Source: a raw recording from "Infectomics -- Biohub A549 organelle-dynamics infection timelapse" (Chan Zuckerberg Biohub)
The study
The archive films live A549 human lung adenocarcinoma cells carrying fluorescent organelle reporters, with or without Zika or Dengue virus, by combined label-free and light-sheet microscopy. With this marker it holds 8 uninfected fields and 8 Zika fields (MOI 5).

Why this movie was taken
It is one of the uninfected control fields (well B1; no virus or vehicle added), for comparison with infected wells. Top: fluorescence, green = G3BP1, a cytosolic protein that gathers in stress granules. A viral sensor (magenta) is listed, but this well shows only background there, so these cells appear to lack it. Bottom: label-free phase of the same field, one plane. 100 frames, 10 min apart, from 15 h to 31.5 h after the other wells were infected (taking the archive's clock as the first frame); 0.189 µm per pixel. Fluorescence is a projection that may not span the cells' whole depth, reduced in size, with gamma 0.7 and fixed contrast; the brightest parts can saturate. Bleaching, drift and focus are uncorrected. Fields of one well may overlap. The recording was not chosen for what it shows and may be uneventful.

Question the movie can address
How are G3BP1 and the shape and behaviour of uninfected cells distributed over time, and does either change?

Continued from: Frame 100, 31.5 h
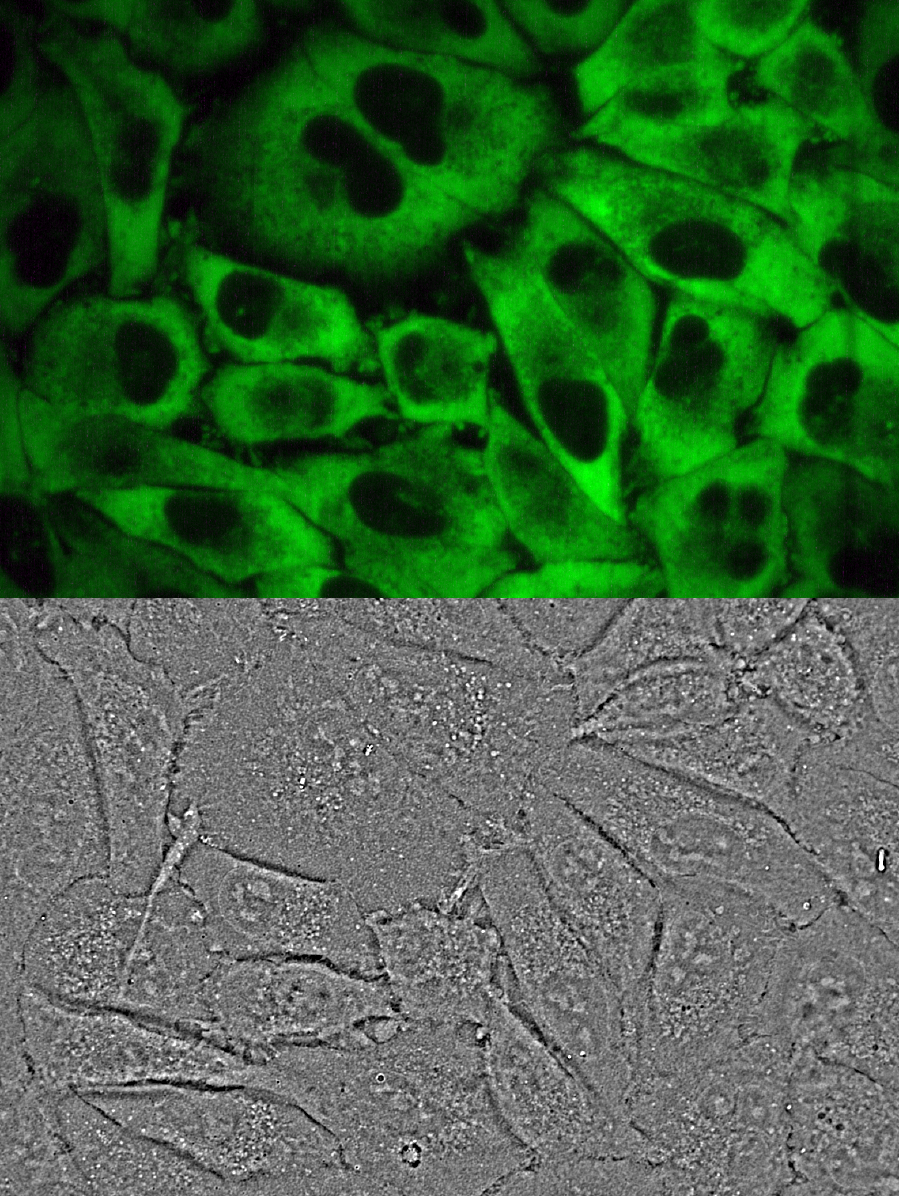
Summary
These A549 cells form a proliferating, motile sheet in which G3BP1 stays dispersed in the cytoplasm and outside interphase nuclei. Early on, cells exchange space by local retraction and spreading, nuclei fold and smooth, and a left-edge cell probably divides at 16.3–16.5 h. From about 19.2 h many cells divide: G3BP1 fills the nuclear area as the envelope probably breaks down, the cell rounds on retraction fibres, then two blebbing daughters separate, respread and rebuild nuclei that exclude G3BP1. I count twelve divisions, plus probable ones cut by the left and top edges. Two cells divide at 19.7–19.8 h, three neighbours together at 21.5 h, two more at 22.5–22.7 h, and others near 23.8, 26.7, 27.3, 28.3 and 29.7 h. Sisters often re-adhere at different rates. Gaps opened by rounding fill as neighbours and daughters move in. One dim cell at the right edge collapses into a blebbing cluster at 24.7–25.0 h, probably dying. By 31.5 h the sheet holds more, often smaller or longer cells. Known stress-granule assembly follows stalled translation; nothing resembling that response appears.

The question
The movie answers this partly. At the scale resolved here, interphase G3BP1 distribution does not change: it is dispersed at 18.8, 25.3 and 31.5 h, with only a few puncta; sampled frames hold 0–6 strongly bright foci each, with no rise. The same count in a Zika field of the archive reaches 22–55 per frame from about 21 h, so the reporter can reveal foci, although these are not shown to be true stress granules. The repeated change is entry of G3BP1 into the nuclear area at mitosis (19.3, 21.2, 25.2 h) and exclusion again afterwards (21.8, 28.8 h). Shape changes often, through rounding, respreading and retraction, mostly reversibly. Total signal falls by about a third, which bleaching, focus or cell shape could explain. Small or brief granules could be missed, especially in the blurred 15.0 h frame or between 10-minute frames.

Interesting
1. One cell stayed undivided for two hours after losing its nucleus (25.2–27.2 h), while its neighbour took about 40 minutes. Slow chromosome alignment may have held its checkpoint, or imaging light may have contributed: in RPE1 cells strong light delays alignment and prolongs mitosis (PMC10620154). The delay is clear; the cause is a guess. Chromatin labelling with varied light dose would test it.

2. The three-compartment cell and two large upper-central cells with lobed nuclei never visibly divided. They could be polyploid or arrested, or simply in a long cycle. I am confident they did not divide, but unsure why. DNA content, lamin staining and a cell-cycle reporter would help.

3. A few puncta persisted beside nuclei, often facing indentations. They could be small condensates, lysosomal reporter or autofluorescence; I am confident of their location, not identity. Centrosome, Golgi and lysosome markers, unlabelled cells, and arsenite with cycloheximide would separate these and show whether the reporter's foci behave as stress granules.

